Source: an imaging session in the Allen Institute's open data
# One picture, 196 times: what wears out in deep visual cortex and what does not

This mouse could not wait. Its job was to lick when a repeatedly flashed picture changed, but each early lick postponed the change, and it licked early on nine trials in ten. A picture typically stayed for 34 flashes, and one stayed for 196. The animal thereby ran an unplanned experiment on its own visual cortex: what happens when the same scene keeps returning for minutes?

Cortical neurons are expected to tire of a repeated stimulus. In this patch of deep primary visual cortex, some hardly tired at all. The population did show a steep fall just after each new picture, but a good part of that fall went with the mouse stopping to drink, and reversed when it ran again. Underneath lay a slower, picture-specific fading that seemed to take minutes to lift. The cells signalled changes well, and gave no false signal of change before the mouse's hundreds of needless licks.

## The circuit and the task

Primary visual cortex (V1) is the first cortical stage of vision. The 136 excitatory neurons described here lay 375 micrometres below its surface, a depth usually assigned to layer 5, which carries cortical output to other areas and to the brainstem. They contained the calcium indicator GCaMP6f, which brightens when a cell fires, and were imaged 31 times a second. The tangle of axons and dendrites between them, the neuropil, gave a second, pooled measure of local activity.

The mouse, a five-month-old female from the Allen Institute's Visual Behavior project, was head-fixed on a running disc. For an hour, one of eight natural pictures flashed for 250 ms, followed by 500 ms of grey. Licking after a change earned water. Occasionally a flash was omitted, 161 times in all. Grey screens came before and after the task, and a short film came last. The pictures were the mouse's second set and nominally "novel", but it had met them in ten earlier sessions.

Although it aborted 1,134 of 1,263 trials, the mouse was watching. It caught 97 of 108 changes, typically in 0.36 s, and licked on 5 of 16 sham changes. Five more changes came with free water. It ran for 92% of the hour. All measurements below come from this one session; other work and guesses are marked as such.

## 1. Some cells barely tire, while their neighbours fade

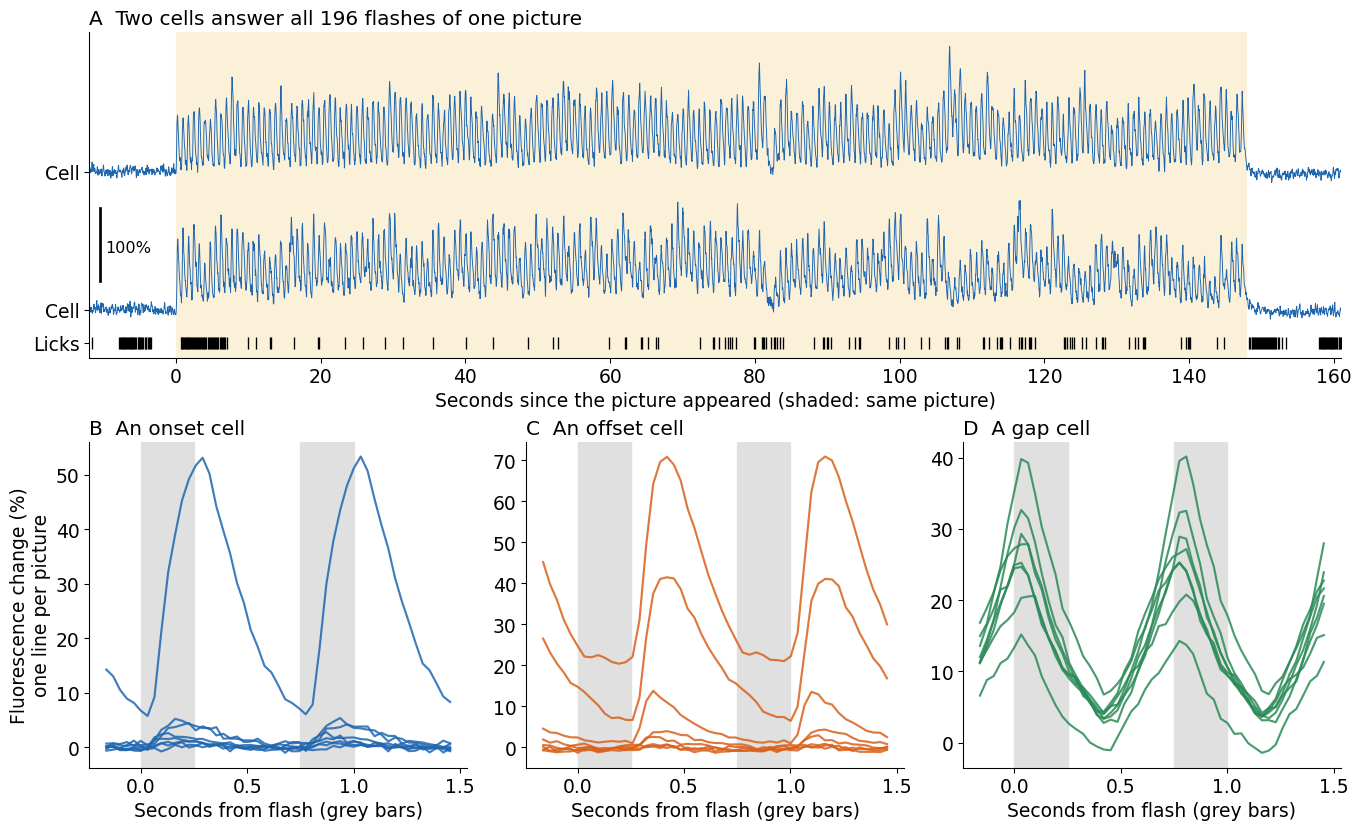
Half the cells (71 of 136) responded clearly to the onset of a picture, beginning about 65 ms after it appeared. These onset cells were choosy. Forty answered just one of the eight pictures, and 66 had the same favourite in two independent halves of the session.

The median onset cell responded detectably to roughly half the repeats of its favourite, but 17 responded to more than 90%. Two cells answered every one of the 196 flashes in the longest run, which lasted 147 seconds (panel A; the dip at 82 seconds is an omitted flash). At its end they still gave 93% and 79% of their responses near the start. Another cell answered all 1,032 flashes of its two preferred pictures and was essentially silent for the other six.

From the tenth flash onward, the median cell kept 70% of its fluorescence response to a picture's first appearance. Twenty-three cells kept more than 80%, and 12 kept less than 40%. This was a stable trait of each cell, correlating at 0.69 between independent sets of runs. Tireless cells were not typical of the surrounding tissue, since the neuropil kept only 33%.

The ranking of the cells is firmer than the size of the loss. The median cell kept 50% with less neuropil light discounted, and only 18% when just distinct calcium events were counted, a measure that favours bursts. Even by that count, the tireless cells kept about half.

Repetition mostly trimmed the later part of each response. The onset cells' signal for a new picture was 0.9 times that for a repeat at 100 ms, but 1.6 times by 260 ms. With less neuropil light discounted, the ratios were 1.3 and 2.0.

Later firing probably depends more on excitation from neighbours, and may therefore be easier to lose. Sheer strength of drive does not seem to protect a cell, since strong responders tired about as much as weak ones (correlation 0.1). Inhibition is a better guess: work in the upper layers of mouse V1 ties differences in adaptation between cells to their mix of inhibitory inputs (Nature Communications 2022, PMC8873261). Either way, this layer can report both that a picture is new and that it is still there.

## 2. Part of the fast "adaptation" comes with drinking

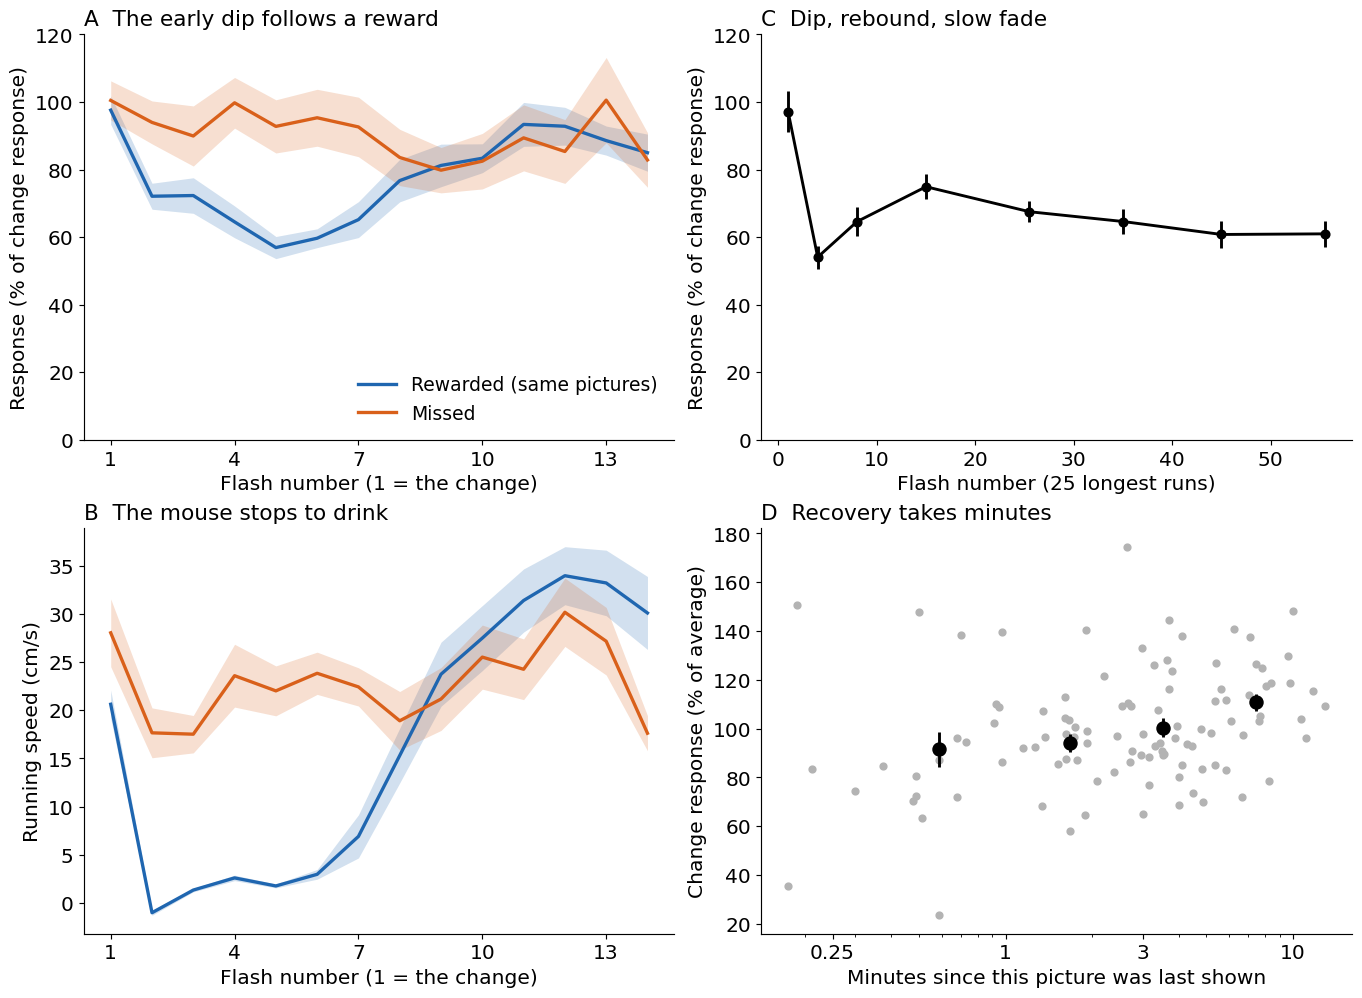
After a rewarded change, the onset cells' response fell to 51% of its first value on flashes 3 to 6. It then climbed back to 73% on flashes 10 to 20, although the same picture kept coming. Simple fatigue cannot produce that rebound. The trough coincided with the roughly five seconds in which the mouse stood and drank.

The 11 missed changes separate the two explanations, because the picture changed but the mouse ran on (panels A and B). After a miss, flashes 2 to 6 evoked 95% of the usual change response. After rewarded changes to the same pictures they evoked 64% (p < 0.001). Ten of the 11 misses lay above the rewarded average for their picture. The two kinds of trial matched on the first flash (100% and 98%) and again on flashes 10 to 20 (88% and 87%). They differed only around the time of the drink.

The gap had opened by flashes 2 and 3, before the pupil shrank or the gaze drifted. Movement of the brain out of focus is an unlikely cause, as unresponsive cells changed brightness by less than 1%. Brief unrewarded licks had no such effect. Rare unrewarded standstills, mostly in the last minutes of the task, lowered responses by 10 to 30 percentage points depending on the measure, so stopping probably contributes.

Fast adaptation is nonetheless real. Counting only distinct calcium events, responses fell to 59% after misses and 31% after rewards. The neuropil fell to 50% and 37%. Six of the misses also involved the picture whose cells adapted least, so the 95% should not be generalised.

Locomotion is known to make V1 responses larger and more sustained (Nature Communications 2024, PMC11289260). The likely account is that this boost is withdrawn during drinking and compounds the adaptation. Stopping, swallowing and reward cannot be fully separated here.

## 3. A slower trace of each picture seems to last for minutes

After the rebound, a second decline set in. In the 25 runs that reached 60 flashes, responses slid from 75% on flashes 10 to 20 to 61% on flashes 40 to 60 (panel C). They fell in 23 of those 25 runs, and by a similar amount when only flashes seen during brisk running were counted.

The effect appeared to outlast the run. A picture returning within a minute evoked 92% of the average change response, whereas one absent for more than five minutes evoked 111% (panel D). Across 106 returns, the correlation with time away was modest (0.29, p = 0.005). It survived allowance for running, pupil size, gaze, the preceding picture and a general growth of responses over the hour, but weakened to 0.20 (p = 0.05) if each picture was allowed its own rate of growth. It was still present 10 to 20 flashes into the new run. It was also specific, since the time since other pictures had been shown predicted nothing. Six of the eight pictures showed the trend, though one went clearly the other way.

One might expect a change to be more startling after a long monotonous run. The cells gave no sign of this. Preceding runs ranged from 11 to 197 flash periods, and their length was unrelated to the change response (correlation 0.02).

Over these intervals, then, the change response seems to reflect how rested a picture's own pathway is, more than how long the wait has been. Depression over minutes has been described in layer 4 of mouse V1, where it requires NMDA receptors (Chaloner and Cooke 2022, PMC9033275). Similar synaptic weakening, local or inherited, is a reasonable guess here.

## 4. Firing carries only a weak trace of the picture across the gap

Fourteen cells fired when a picture disappeared, peaking 70 to 300 ms after its removal (first figure, panel C). Four were also onset cells. These offset cells could be just as choosy, with eight answering a single picture.

Their echo was brief. From the population's activity, with the indicator's afterglow discounted, the picture could be identified on 95% of held-out flashes at 100 to 200 ms after onset. Accuracy fell to 41% at 400 to 500 ms, and to 23% at 600 to 700 ms, against a chance level of 12.5%. During an omitted flash it was 17%.

The trace did not vanish, however. The last 250 ms of the gap, taken together, still identified the picture about 35% of the time. In that window, five of the seven gap cells described in the next section were two to seven times as active after some pictures as after others.

These cells therefore hold a real but much weakened record of the picture in ongoing firing by the time the comparison is needed. The loss fits a proposal, based on this same task, that the memory resides in temporarily weakened synapses (PLoS Computational Biology 2021, PMC8480767). A role for persistent firing, here or elsewhere, is not excluded.

Silence in the task did not mean that a cell was blind. Of 46 cells with no clear response to the flash cycle, about half responded reliably to the film. The strength of a cell's best picture response said nothing about its best film response (correlation −0.02). The eight pictures may simply have been the wrong ones, but the mouse was also mostly still during the film, so its state could matter too.

## 5. The cells that answer omissions are cells that like grey

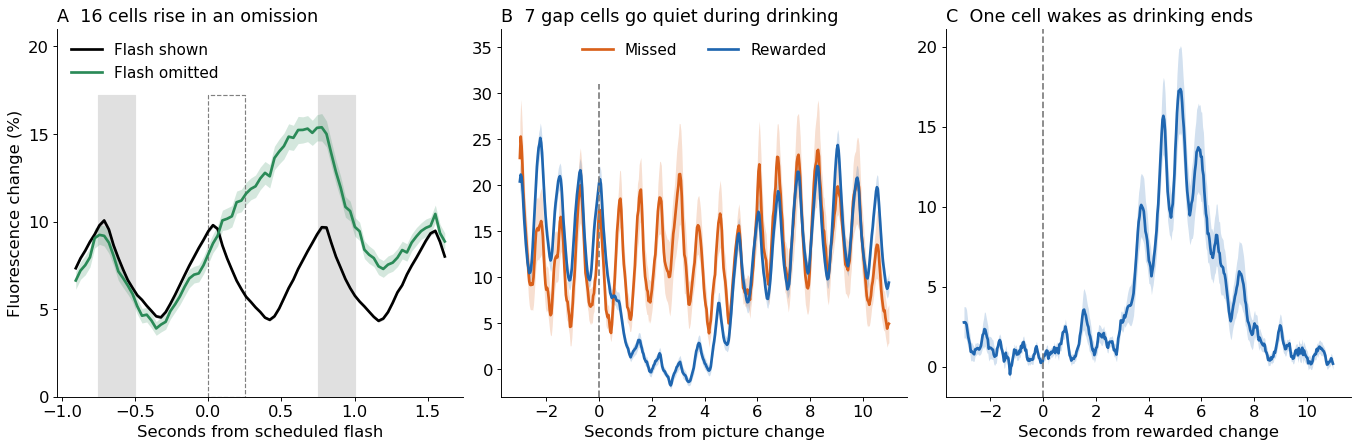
Seven gap cells worked in opposite phase to the onset cells, for most or all of the pictures. A flash shut them off within about 100 ms. They resumed about 200 ms after it ended and stayed active until the next one.

Sixteen cells, including six of these seven, rose above their usual level when a flash was omitted (panel A). This resembles a signal that an expectation has been violated, but a simpler reading covers much of it. The group's rise began before the flash was due and continued smoothly through the empty slot. Ordinary flashes suppressed the group. All 16 also ranked among the 30 most active cells while the mouse ran in front of a plain grey screen, with no flashes to expect. An omission seems mainly to spare them their next dose of suppression.

Release is not quite the whole story. During omissions these cells gave 1.7 times the fluorescence signal they gave on the prolonged grey screen, and 2.7 times the calcium event activity. A rebound from inhibition could supply that excess, as could a real expectation signal.

In upper cortical layers, inhibitory neurons of the VIP class ramp up between familiar pictures and through omissions, while such ramps are rare in excitatory cells (eLife 2020, PMC7043888). Here a small group of deep excitatory cells behaved similarly, with pictures learned only after the original training. They may share an input with VIP cells or be disinhibited by them, but no interneurons were recorded.

## 6. Drinking switches off the gap cells, and wakes one oddity

The gap cells were far more sensitive to behaviour than the onset cells. Between 1.5 and 4.5 seconds after a rewarded change, their calcium events dropped to 24% of the earlier level and their rhythm almost vanished (panel B). After missed changes they carried on at about 120%, a loose estimate from so few trials. Unrewarded standstills also cut their fluorescence signal, to about 40% of its running level, and rest in front of the plain grey screen halved it. They are most active with both a blank screen and a moving animal, as if a locomotion-related drive excites them and each picture vetoes it.

One cell did nearly the reverse (panel C). It was quiet during most of the task, but fired after 34 of the 102 rewards, peaking about five seconds after the change. That was just after the pupil reached its smallest size and about when running resumed. It could be mistaken for a late reward signal. On the grey screen, however, with no water on offer, its signal was more than three times larger at rest than during running. It is more probably a cell of quiet wakefulness, for which a drink was almost the only opportunity this restless mouse provided.

## 7. The legs predict a needless lick better than the cells do

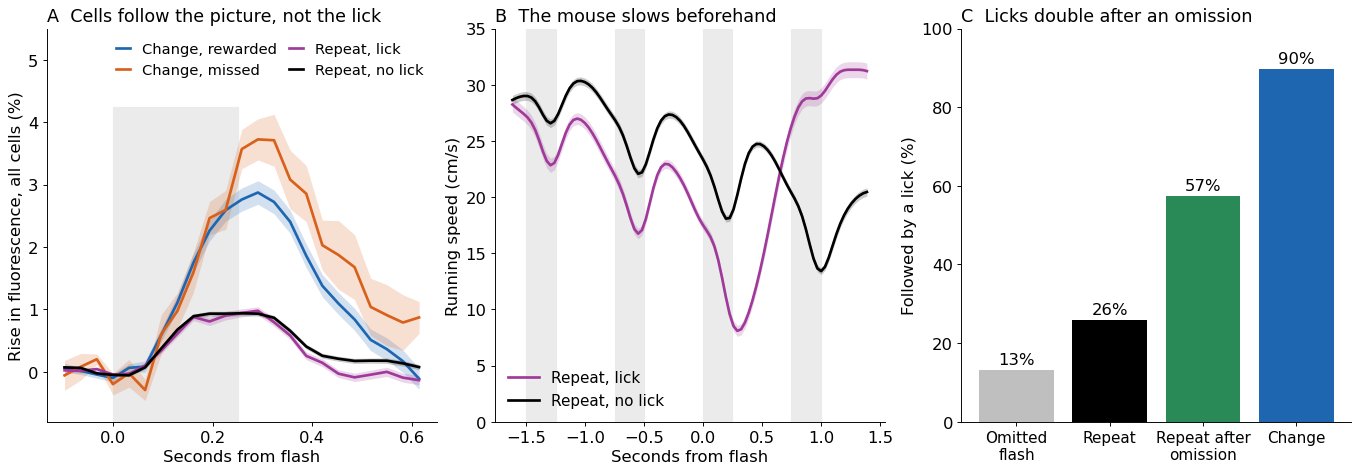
Within 250 ms, before the typical lick, the population distinguished a change from a repeat with a score of 0.88 on held-out trials. On this scale 0.5 is chance and 1 is perfect. The signal was about as clear on missed changes (0.89) as on rewarded ones (0.88), although 11 misses could conceal a small difference. Panel A shows the raw rise in fluorescence, which understates repeats because they start on the tail of the previous response. The higher peak for misses reflects which pictures were missed.

Were the premature licks moments when V1 mistook a repeat for a change? Of 1,510 repeats that followed a pause in licking, 391 drew a lick. These looked no more like changes than the others did (score 0.50, 95% interval 0.47 to 0.53). Other patterns across the cells did predict the lick weakly, just before the flash (0.54) and during it (0.56 to 0.59). They seem mostly to mirror the animal's movement, since the scores fell to about chance once running, the picture and timing were allowed for.

The mouse's gait did better (panel B). On average the animal braked with each flash, and before a needless lick it was already slower during the preceding grey interval, at 22 against 27 cm/s. Speed alone scored 0.62, even allowing for the time since the last lick. These licks were thus partly prepared before the picture arrived, although the flash set their timing, typically 0.3 s after its onset. They probably arise in circuits for timing and action beyond V1, although 136 neurons are a small sample of what the mouse could consult.

## 8. A missing flash makes the next one look slightly new

One kind of error did have a counterpart in the cortex. After a pause in licking, the mouse licked during only 13% of omissions, but licked at 57% of the unchanged pictures that followed one (31 of 54). The rate for ordinary repeats was 26% (panel C), and the time since the last lick did not explain the difference.

After the longer rest, onset cells responded 11% more strongly than to the flash before the omission (p < 0.001). The neuropil response rose from 33% to 47% of a true change response. Among these flashes, however, those that looked more like changes were not reliably the ones that drew licks.

The weakened-synapse model predicts both the larger response and the extra licks: synapses partly recover during the pause, so an old picture passes for a new one. The recovery here was small beside the doubling of licks, however. A mouse primed to act, and denied its usual cue, may simply discharge the lick at the next flash.

## What this patch of cortex does

These deep cells give a sparse, dependable report of which picture is on the screen, while a small opposing group marks the blanks between pictures. The report is scaled by the last flash, by whether the animal is running or drinking, and probably by the last several minutes. Because reward follows change so closely in this task, the effect of drinking can easily be mistaken for adaptation. The needless licks probably arise elsewhere, and in this mouse they were partly prepared before there was anything to see.

